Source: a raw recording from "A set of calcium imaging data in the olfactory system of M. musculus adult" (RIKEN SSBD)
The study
In vivo two-photon GCaMP imaging at several levels of the adult mouse olfactory system (sensory neuron cell bodies, their axon terminals in glomeruli, mitral/tufted cells), comparing activity during nasal airflow and during odors at several dilutions.

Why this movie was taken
It is one of a series of odor trials. A living, tracheotomized mouse expresses GCaMP3 (brighter when calcium rises) in mitral/tufted cells; that the signal is from their dendrites in glomeruli is inferred. Odor: eugenol 1:1000 (dilution inferred from the file name), with artificial sniffing, one cycle per 0.6 s (inferred). Stimulus times are not recorded; onset near 55 s is inferred from sampled trials of the series. Both panels show the same 509 x 509 µm field. Left: fluorescence. Right: dF/F against the mean of 48-53 s (black no change; red, yellow, white increasing; blue, cyan decreasing). 88 frames, 0.429 s apart, 3-frame running mean, from 39.9 to 77.3 s of an 81 s recording. No motion or bleaching correction; detector offset not subtracted. Single sniffs cannot be resolved, and fast flicker or banding may be aliasing.

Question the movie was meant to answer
Does calcium in these glomerular-level structures change around the odor presentation, and if so where, when and in which direction?

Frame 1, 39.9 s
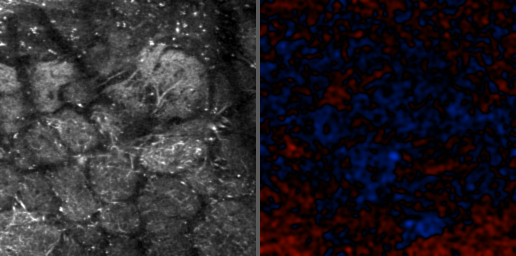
This is the input layer of a living mouse's olfactory bulb, where each glomerulus collects axons from sensory neurons that, as known from other work, express the same odorant receptor. Those axons release glutamate onto the tuft dendrites of mitral and tufted cells, while periglomerular and short-axon cells adjust the transfer by inhibition. GCaMP3 is probably in the mitral/tufted dendrites: rounded neuropil territories, many roughly 80-120 µm across, abut one another, and a thick process branches inside the largest, as an apical dendrite does on entering its tuft. The dark seams between them are probably unlabelled juxtaglomerular cell bodies, and the broader dark bands probably blood vessels.

Artificial sniffing draws air through the nose, and airflow alone can drive some sensory neurons, so these dendrites need not be silent before odor. Eugenol, expected near 55 s, should engage only glomeruli whose receptors bind it, and local inhibition could lower calcium in others.

For now the dendrites appear to be at a pre-odor baseline. Calcium differs only weakly and patchily from the later reference period, with a few glomeruli slightly below it. Brightness differences among glomeruli may reflect GCaMP expression as much as activity, and the faint broad elevation along one edge of the field may be sniff aliasing or drift.

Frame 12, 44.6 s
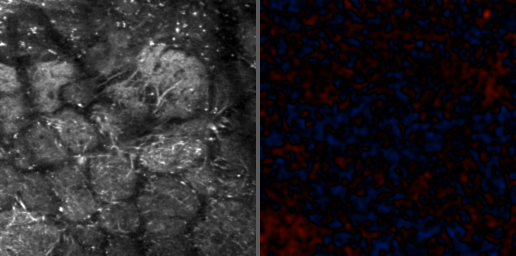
The mitral/tufted dendrites are still at a fluctuating pre-odor baseline, and no glomerulus shows a sustained calcium response. The central glomeruli that started slightly below the reference rise weakly above it around 40.8 s and again near 42.5 and 43.8 s, then return to or just under it by 44.6 s. The small lower glomerulus that was clearly low at first reaches reference near 42 s but dips again at 42.9-43.8 s, so its calcium is wandering rather than either recovering or being held down. The broad edge elevation has shrunk to one corner.

Several neighbouring glomeruli rise and fall together, which would fit weak airflow-driven input shared across receptor types. The roughly 1.5 s recurrence is about what a 0.6 s sniff would look like at this frame rate, so its apparent tempo is probably aliased. Spontaneous bursting of tufted cells or slight tissue movement could also contribute. The tufts and dendritic branches keep their arrangement, so there is no sign of a large shift in tissue or focus.

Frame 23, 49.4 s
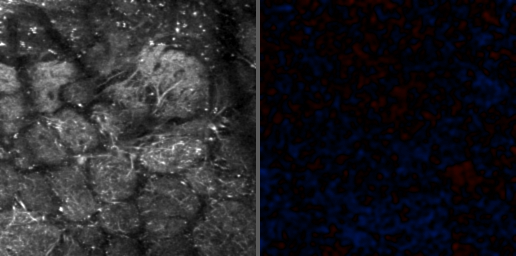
The mitral/tufted tufts remain in the pre-odor state, with some glomeruli still sharing a weak rhythm and others going their own way. Several central glomeruli rise weakly together at 45.5 s, drop back and rise again by 46.8 s, close to the 1.5 s alias expected from the sniff. Meanwhile, a small territory at the base of the large lower glomerulus stays below reference from 45.5 to 46.8 s. At 48.5 s the filament-rich oval glomerulus is slightly elevated while the dimmer member of the left-hand pair is lowered. The small territory beside the large lower glomerulus dips around 46.3-46.8 s, then stands alone above reference at 49.4 s.

These changes follow glomerular borders and have opposite signs, so drift or whole-field movement explains them poorly. They probably reflect ongoing activity within each glomerulus: weak airflow input, tufted-cell bursting or local inhibition, with sniff timing aliased. None persists as a response. The frames after 48 s also fall within the reference window, so the quieter map there does not show that activity has fallen.

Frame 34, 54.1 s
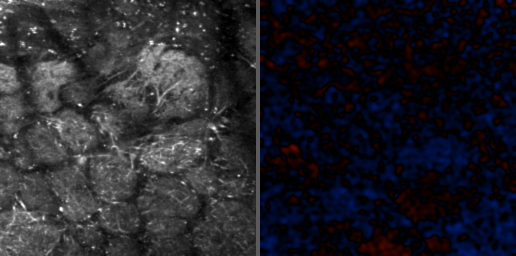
The mitral/tufted dendrites are still at baseline just before the expected odor onset, and no glomerulus holds a response. At 50.2 s the filament-rich oval glomerulus, several central and lower glomeruli and part of the left-hand pair rise weakly together. The small territory that stood alone at 49.4 s does not join them and falls slightly below reference. By 51.1 s most of this rise is gone and the oval is slightly low. The oval, the central round glomerulus and the one beneath it dip together at 52.4 s; the oval and the one beneath recover by 53.2 s, whereas the round one stays 3-4% low to 54.1 s. At 54.1 s the oval is low again while the large lower glomerulus is weakly raised.

Shared airflow input, sampled too slowly to follow each sniff, probably links the glomeruli that move together, with local inhibition or bursting setting others apart. The brightest, largest glomerulus stays near reference throughout, so resting brightness does not predict these fluctuations. The mixed signs at 54.1 s are no larger than earlier flicker and are not evidence of eugenol's arrival.

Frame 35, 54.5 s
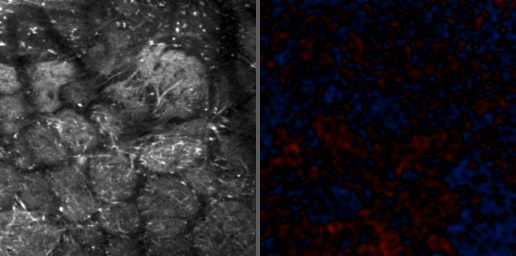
The mitral/tufted dendrites still show baseline fluctuation, with no clear eugenol response. Calcium in the filament-rich oval glomerulus goes from slightly below reference to slightly above it in one frame step. The brighter member of the left-hand pair rises weakly too, and the large lower glomerulus and the small territories near the bottom of the field stay weakly raised. The rise is not general: the glomerulus below the left-hand pair stays low, the territory at the lower right becomes or remains low, and the largest, brightest glomerulus stays near reference.

The oval made similar swings before odor was expected, so another round of airflow-driven input, with sniff timing aliased, is the simplest explanation. Local inhibition may hold the low glomeruli down, but this is a guess. Because each frame averages three, the first odor-driven input could be blended in if onset came slightly early; only a rise that persists and grows in particular glomeruli would show that.

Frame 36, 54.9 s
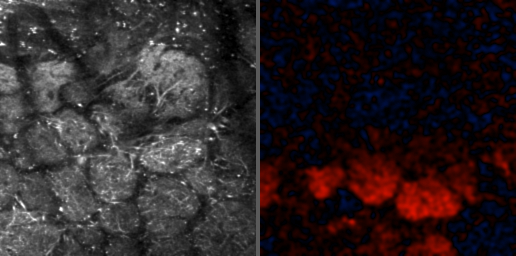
The first strong, glomerulus-selective calcium rise has begun, probably as eugenol-activated sensory axons release glutamate onto mitral/tufted tufts. Within one frame step the large lower glomerulus, the central round one and the upper part of the one below the left-hand pair rise far above earlier flicker; territories at the left edge and near the bottom join them. The rise fills neuropil up to the dark seams, as expected if each tuft pools input from one receptor type.

The lower part of the glomerulus below the left-hand pair stays slightly low, as does the lower-right territory, while the oval rises only weakly. Tissue structure is unchanged, arguing against movement. The largest, brightest glomerulus remains near or slightly below reference, which could reflect absent input or weak inhibition. If frames are scanned from top to bottom, however, upper glomeruli were sampled slightly earlier, so their silence is not yet conclusive. Three-frame averaging also blurs onset, and persistence remains to be shown.

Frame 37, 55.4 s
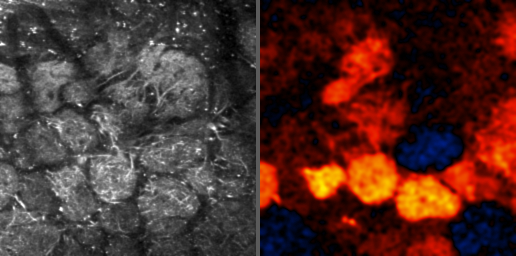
Eugenol, or the first sniffs carrying it, is now probably producing a mixed map of excited and suppressed mitral/tufted tufts. Calcium climbs further in the central round glomerulus, the large lower one and the upper part of the one below the left-hand pair. That last rise stops sharply at the lower part, suggesting two separate glomeruli.

Two dim territories beside the largest glomerulus, the filamentous region below them and neuropil along the right edge have newly joined. Their apparent delay could come from scan order, as cautioned earlier. The largest glomerulus itself stays near reference, so its lack of response is now more convincing.

The oval switches from a weak rise to a clear drop across its whole territory, while the lower-left and lower-right glomeruli also fall below reference. Sharp glomerular borders argue against movement. Lateral inhibition through short-axon and periglomerular cells could explain these drops, as could reduced airflow-driven input; whether they last remains to be seen.

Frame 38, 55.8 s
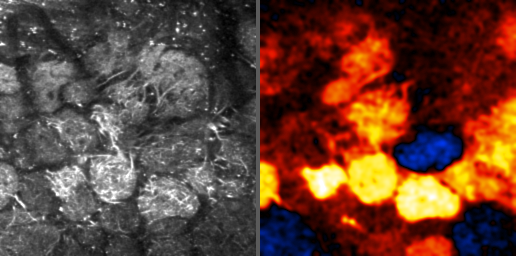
The excited mitral/tufted tufts are still accumulating calcium, probably because odor-driven glutamate input continues with each sniff. The rise deepens in the large lower glomerulus, the central round one and the upper part of the one below the left-hand pair, where filaments now brighten in the raw fluorescence too. A step blurred by three-frame averaging would also climb for about this long, so the true onset may be abrupt.

The filamentous region below the largest glomerulus and the right-edge neuropil climb steeply from weak starts; scan order and averaging could account for part of the filamentous region's lag. The small territory beside the large lower glomerulus roughly doubles, in proportion to the central round one level with it, so its tufts are driven less strongly rather than later.

The oval's suppression also doubles, from about 7% to 13% below reference, while the neighbours surge; averaging of an abrupt drop could give the same step. Both lower-corner glomeruli are much more weakly suppressed, by about 4-7%. The largest glomerulus rises no more than the faint haze over the whole field, so it still shows no response of its own.

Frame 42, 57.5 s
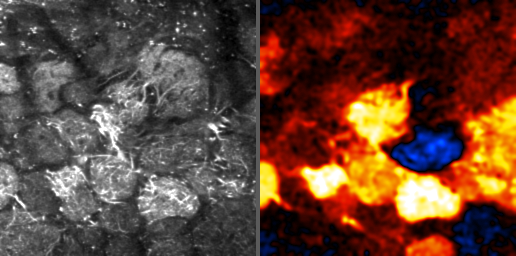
The responding glomeruli now separate into transient and sustained types, so local processing is probably reshaping the eugenol input. The two dim territories beside the largest glomerulus peak around 55.8-56.2 s and drop steeply by 56.7 s; by 57.5 s the larger one is close to reference, while the smaller keeps a residue of about 20%. The central round glomerulus and the small territory beside the large lower one fall to about half their peaks and remain elevated, and the right-edge neuropil loses about a quarter. Meanwhile the filamentous region keeps climbing, along with a process extending from it beside the largest glomerulus, probably one of its dendrites, and the large lower glomerulus stays high.

Odor ending would not explain these opposite courses. Receptor adaptation, presynaptic inhibition of sensory axons or lateral inhibition could each shorten a response; the movie cannot separate them. In other mice, glutamate reaching these dendrites already shows adapting, sustained and facilitating courses (PMC8059884), so part of the difference may arise in the input. The fast fall in the dim pair suggests that its drive stopped abruptly.

Suppression diverges too: the oval stays low, the lower-left glomerulus nearly recovers by 57.5 s, and the lower-right one fluctuates.

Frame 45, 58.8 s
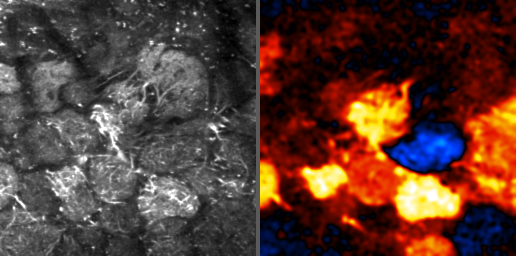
Excitation in the mitral/tufted tufts is now waning at rates specific to each glomerulus, while suppression deepens. Calcium in the central round glomerulus falls quickly until about 58.4 s, then levels off at a weak elevation near 36%. The large lower glomerulus loses only about a tenth and the filamentous region about a sixth, so the latter's climb has ended; the right-edge neuropil loses more than a quarter and the small territory beside the large lower glomerulus halves again. Bright spots along the round glomerulus's border hold steady as its interior fades, so they probably belong to other processes. Receptor adaptation or growing inhibition could explain these declines; a general loss of odor would not easily spare some neighbours.

The oval sinks further across most of its territory, to about 22% below reference, and the lower-right glomerulus becomes more evenly suppressed. The oval's drop continues without stronger excitation nearby, which fits slow inhibition, falling airflow-driven input or calcium clearance, although less scattered light from fading neighbours could add to it. The lower-left glomerulus falls again, so its recovery was temporary.

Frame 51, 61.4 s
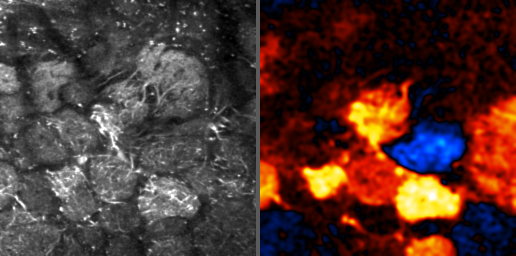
The eugenol-evoked map now changes slowly, with excited and suppressed mitral/tufted tufts side by side. Over 2.6 s calcium falls by about an eighth in the large lower glomerulus, a fifth in the filamentous region and a quarter in the right-edge neuropil. GCaMP3 would lose most of its signal in that time if input had stopped, so sensory drive or recurrent dendritic excitation probably continues, with slow adaptation or inhibition trimming it. The left-edge glomerulus fades somewhat more, by nearly a third, while the central round one drifts from about 36% to 28% after its earlier fast fall. Decline rate therefore still depends on the glomerulus.

The oval has stopped sinking in any substantial way, so its suppression has nearly reached a plateau. It stays low while its excited neighbours fade, which fits sustained inhibition or a lasting loss of airflow-driven input; this cannot tell them apart. The lower-right glomerulus also stays slightly low, whereas the lower-left one dips, partly recovers by 60.5-61.0 s and dips again.

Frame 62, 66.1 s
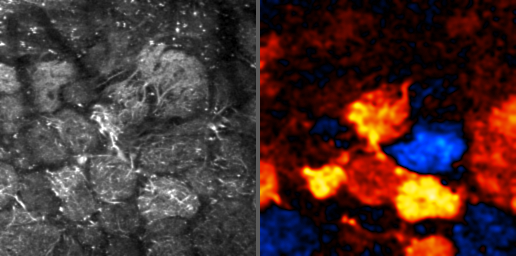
The eugenol map keeps its layout for another 4.7 s, so odor input to the mitral/tufted tufts has probably not ended, although the responses shrink. Calcium in the large lower glomerulus, the filamentous region and the right-edge neuropil falls by about a fifth, the central round glomerulus stays at a weak elevation, and the largest glomerulus stays near reference. This uneven loss fits local receptor adaptation or growing inhibition better than bleaching, which should dim all of them.

The excited glomeruli also swing together about every 1.5 s, the alias expected from a 0.6 s sniff, so their drive probably still arrives with each breath. Three-frame averaging passes only about a fifth of this rhythm, so the real swings are larger than they look. The two lower-corner glomeruli show a weaker swing around a slightly lowered mean, low near 61.4, 63.1, 64.4 and 66.1 s. The oval holds its plateau, and during odor its swing has shrunk to about a third of its pre-odor size. Its tufts have therefore probably lost airflow-driven excitation, or been shunted by inhibition so that it no longer shows; little calcium left to swing could also contribute.

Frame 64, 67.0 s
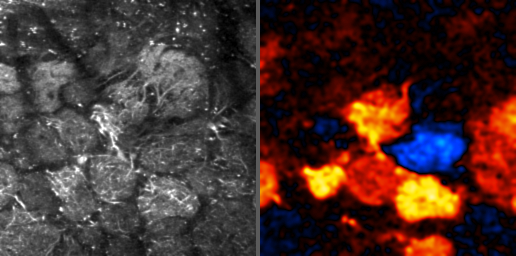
The excited mitral/tufted tufts keep their calcium through this 0.9 s, so eugenol drive has probably not stopped. The upper part of the glomerulus below the left-hand pair, the filamentous region and the central round glomerulus rise by several percent at 66.6 s and settle back by 67.0 s, another turn of the aliased sniff rhythm, while the large lower glomerulus barely changes and the oval stays fully suppressed.

The two lower-corner glomeruli climb back toward reference together, partly by 66.6 s and further by 67.0 s, leaving weak, patchy suppression. Unlike the excited glomeruli they are still rising at 67.0 s. Their own 1.5 s alternation could do this, but so could release from inhibition or returning airflow input at odor offset, particularly since each frame averages its neighbours.

A small territory beside the filamentous region stays slightly below reference without joining this swing, as does the oval. Suppressed tufts thus differ in how far they follow the shared rhythm, perhaps because some retain more airflow-driven input.

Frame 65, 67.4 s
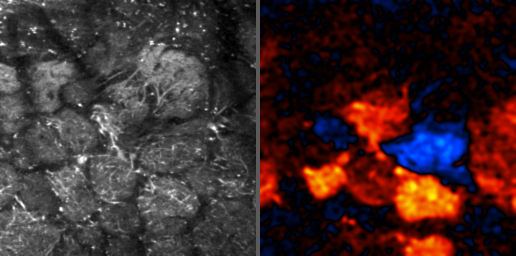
Eugenol drive to the mitral/tufted tufts is probably ending, because the excited glomeruli now lose calcium together. In one frame step it drops clearly in the large lower glomerulus, the filamentous region, the central round glomerulus, the upper part of the one below the left-hand pair and the right-edge neuropil. Earlier declines were slow or glomerulus-specific, so a shared loss of input fits better than adaptation. GCaMP3 decay and frame averaging would leave the remaining signal. The largest glomerulus stays near reference, arguing against whole-field dimming, but one step needs confirmation.

Suppression does not lift in parallel. The oval stays low, and weak suppression deepens in the small territory beside the filamentous region. The small territory beside the large lower glomerulus, strongly excited early in the odor and since faded almost to reference, now slips below it where it adjoins the oval. Inhibition may outlast excitation there, or fading scattered light from neighbours may unmask these decreases. The lower-corner glomeruli are now at or just below reference, so release at odor offset is plausible alongside airflow rhythm.

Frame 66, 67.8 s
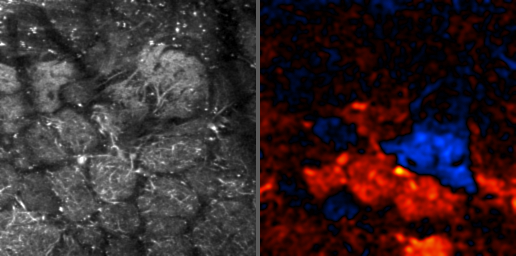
Eugenol drive to the mitral/tufted tufts is probably ending, since the fall seen at 67.4 s continues. Calcium drops steeply in the large lower glomerulus, the filamentous region, the upper part of the glomerulus below the left-hand pair and much of the right-edge neuropil, with filaments dimming in raw fluorescence too. The territory near the bottom falls less.

The central round glomerulus instead rises across its whole territory, so its brief dip does not fit a simple shared loss. Its tufts may be rebounding as lateral inhibition lifts, since this glomerulus faded early in the odor; a delayed sensory input or an aliased sniff could look similar until the rise persists.

Suppression also diverges. The oval eases from about 24% to 18% below reference, while the small territory beside the large lower glomerulus, excited during odor, sinks to about 14% below. The lower part of the glomerulus below the left-hand pair becomes coherently low, perhaps unmasked as its active neighbour fades. The lower-left glomerulus rises about 8% above reference and the lower-right one 3%, more than their odor-time swing, which favours release or resumed input at offset over rhythm alone.

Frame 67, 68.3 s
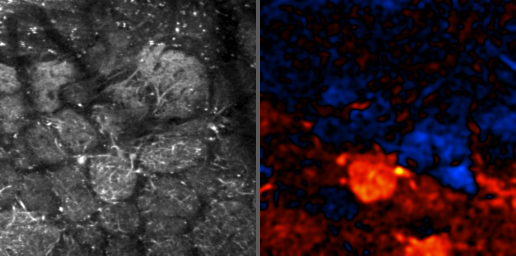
Eugenol drive to most of the excited mitral/tufted tufts has probably stopped, while the central round glomerulus generates a response of its own. Calcium in the large lower glomerulus and the upper part of the one below the left-hand pair falls to a faint residue. The filamentous region and the smaller of the two early-transient dim territories drop below reference, as does part of the right-edge neuropil, which may reflect lingering inhibition. The round glomerulus, by contrast, climbs again across its whole territory, and its filaments brighten in the raw fluorescence. This strengthens the case for an offset rebound, though a delayed sensory input or a single burst blurred by averaging remains possible. The territory near the bottom also stays high, so offset is not uniform.

Suppression of the oval eases over much of its area, but the small territory beside the large lower glomerulus deepens slightly further. That territory has thus gone from excited during odor to suppressed after it, opposite to the oval beside it. The lower-corner glomeruli rise to about 11% and 7% above reference, fitting release or resumed input at offset. The spot at the round glomerulus's border persists as its neighbours fade, so it probably does not belong to them.

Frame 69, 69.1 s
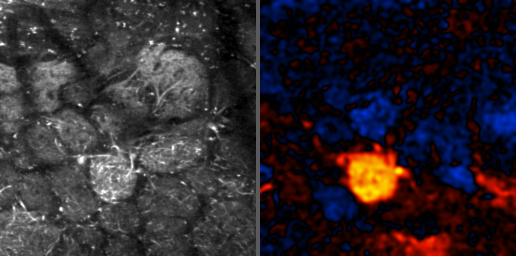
The central round glomerulus now dominates the field, its mitral/tufted tufts still gaining calcium after most eugenol-driven activity has gone. The gain fills the territory evenly, its filaments brighten in raw fluorescence, and it continues at every step since 67.8 s. Frame averaging of one brief burst could hardly stretch that far, and two further eugenol trials of this field show the same late rise, so it is neither a chance burst nor an averaging effect. Release from inhibition remains possible. Alternatively, its sensory neurons may have been adapted or in depolarization block during odor and resumed firing as the concentration fell; the movie cannot decide. Short processes at its upper edge brighten too, probably as parts of the same dendrites, whereas the bright border spot stays level and may belong to another cell.

Elsewhere, calcium in the territory near the bottom wanes slowly, and the lower-corner glomeruli slip back toward reference. Suppression eases further in the oval and somewhat in the small territory beside the large lower glomerulus, but deepens in the filamentous region and the lower part of the glomerulus below the left-hand pair. These two flank the active glomerulus, so it may be recruiting lateral inhibition, though after-inhibition from odor could do the same.

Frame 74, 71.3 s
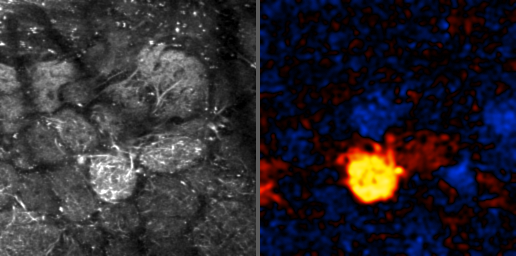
The central round glomerulus is now holding a prolonged post-odor response, so its mitral/tufted tufts must still be receiving excitation. Their calcium rises quickly to about 80% above reference by 69.6 s, then swings between 75% and 86% through 71.3 s, as the aliased sniff would do. It reached about 115% just after odor onset, so GCaMP3 is not at its ceiling. A plateau that still follows the breath fits continuing sensory input, perhaps residual odor on neurons relieved of adaptation or block, better than a brief release from inhibition or dendritic excitation alone.

The neighbouring oval moves from slightly below reference to weakly above it by 69.6 s and peaks with the round glomerulus at 71.3 s, so its odor-time suppression has lifted and it again follows the airflow rhythm. The left-edge glomerulus, which had faded to about 4%, rises again to 16%. Other tufts do not recover: the filamentous region, the small territory beside the large lower glomerulus and the low territory on the round one's other flank remain about 5-12% below reference. Lateral inhibition from the round glomerulus and lingering after-inhibition both remain possible. The territory near the bottom loses its remaining excitation by about 70.4 s.

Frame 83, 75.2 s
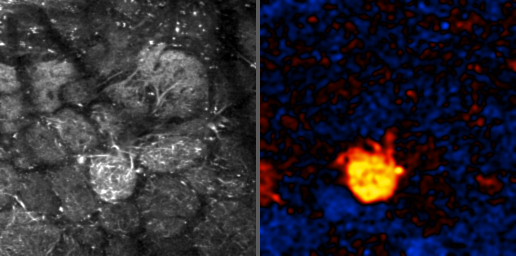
The central round glomerulus remains excited about 7 s after the general offset, while several tufts around it return toward baseline. Its mitral/tufted calcium keeps swinging between about 74% and 86% with the 1.5 s aliased sniff, and the dip at 75.2 s is one trough of that rhythm. GCaMP3 would have decayed well before this without continued input, so residual odor on high-affinity receptors probably sustains it with each breath, with recurrent dendritic excitation perhaps adding to it. The left-edge glomerulus also stays 14-21% raised after its second rise, so late activity is not unique to the round one.

After-inhibition fades gradually: the right-edge neuropil and the small territory beside the large lower glomerulus lose most of their suppression by 73.4 s, and the filamentous region by 73.9 s. The oval rises weakly with the round glomerulus at 72.6 and 74.3 s and falls with it between, as shared airflow input would predict. The low territory on the round glomerulus's other flank stays about 8-12% below reference, easing only briefly with that rhythm; local inhibition from its active neighbour remains possible. However, tufts near the bottom of the field also sink by similar amounts, so a slow general loss of activity, focus or indicator could explain it.

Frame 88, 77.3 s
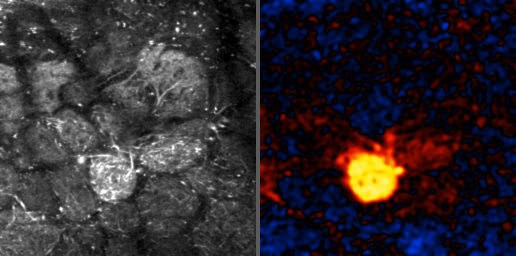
The central round glomerulus is still excited about 9 s after the general offset, and it still responds to fresh input. Its mitral/tufted calcium peaks near 75.6 s, dips to about 68% at 76.4 s and climbs across the territory to about 89% by 77.3 s, the highest since offset, so the sniff rhythm continues and recovery has not begun.

At 77.3 s the oval, the large lower glomerulus and neuropil on the round one's other side rise weakly together. This resembles the shared pre-odor fluctuation, so airflow-driven input, aliased by slow sampling, probably adds to the round glomerulus's prolonged excitation. The low territory on its flank eases in the same step, from about 11% to 5% below reference, so it shares this input while staying low overall; inhibition from the round glomerulus is neither shown nor excluded.

The small territory at the base of the large lower glomerulus rises alone, peaks near 76.0 s and is back by 76.9 s, probably a local burst. Most of the network is thus back to baseline fluctuation, with the glomeruli nearest the bottom of the field still some 5-10% low, while the round glomerulus has not recovered by the movie's end.

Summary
In each glomerulus, sensory axons excite mitral/tufted tuft dendrites while local interneurons regulate them; here GCaMP3 probably reports calcium in those tufts. Before odor (39.9-54.5 s), weak fluctuations, often shared and recurring at the 1.5 s alias of the sniff, are probably driven partly by airflow. From 54.9 s, calcium rises in selected glomeruli, including the large lower and central round ones, and by 55.4 s it falls in the oval and, weakly, in both lower-corner glomeruli. Two dim territories peak near 56 s and lose most of their response within about 1.5 s, and the round glomerulus fades from about 115% to under 40%. Other responses shrink slowly but last until about 67 s, so eugenol drive probably continues that long. From 67.4 s most excited tufts lose calcium together, several dropping below reference, while the oval's suppression eases over about 2 s. The round glomerulus instead climbs from 67.8 s, reaches a plateau near 80% by 69.6 s and swings around it with the sniff rhythm to the end, when most of the network fluctuates near baseline. Receptor input, adaptation and local inhibition probably shape these different courses, but the movie does not separate them.

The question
Yes: calcium changes around the expected odor time, in both directions and along glomerular borders. Increases begin at 54.9 s and decreases are clear by 55.4 s; 61.4 s shows both maintained. The large lower glomerulus, filamentous region and right-edge neuropil rise, the oval falls to about 25% below reference, and the largest glomerulus stays near reference. Most increases end from 67.4 to 68.3 s, whereas the round glomerulus has a second large increase afterward (69.1-77.3 s), smaller than its onset peak but far above its level late in the odor. Where and in which direction are answered clearly, and two further eugenol trials of this field repeat the main map and time course. When, and the link to eugenol, are answered partly: stimulus times are unrecorded, frames are averaged, and there is no odorless control.

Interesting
1. The round glomerulus responds in two bouts: about 115% at onset, under 30% late in the odor, then about 80% after the general offset. Both further trials show this, so the pattern is certain; its cause is not. Its sensory neurons may leave adaptation or depolarization block as concentration falls, or its tufts may escape inhibition. The late plateau still swings with the sniff, which favours continuing sensory input. Imaging its sensory axon terminals across eugenol dilutions, with odor concentration measured, would separate input from bulbar rebound.

2. The oval's suppression stops at its border, plateaus, and outlasts most of its neighbours' excitation by about a second; its airflow rhythm shrinks during odor and returns afterward, as in both further trials. This could mean slow lateral inhibition or reduced airflow-driven input. In other mice, suppressed mitral/tufted calcium nearly always came with less glutamate input (PMC8059884), which makes the second more attractive. I am confident of the decrease, not of its cause. Imaging its axon terminals and silencing short-axon or periglomerular cells would test both, and odor without airflow pulses would test the second.

3. The two dim territories lose most of their response by 57.5 s while neighbours stay active, and do so in both further trials, so response duration is set glomerulus by glomerulus. Receptor adaptation or presynaptic inhibition could do this; terminal imaging and GABA-B receptor blockade would test it.

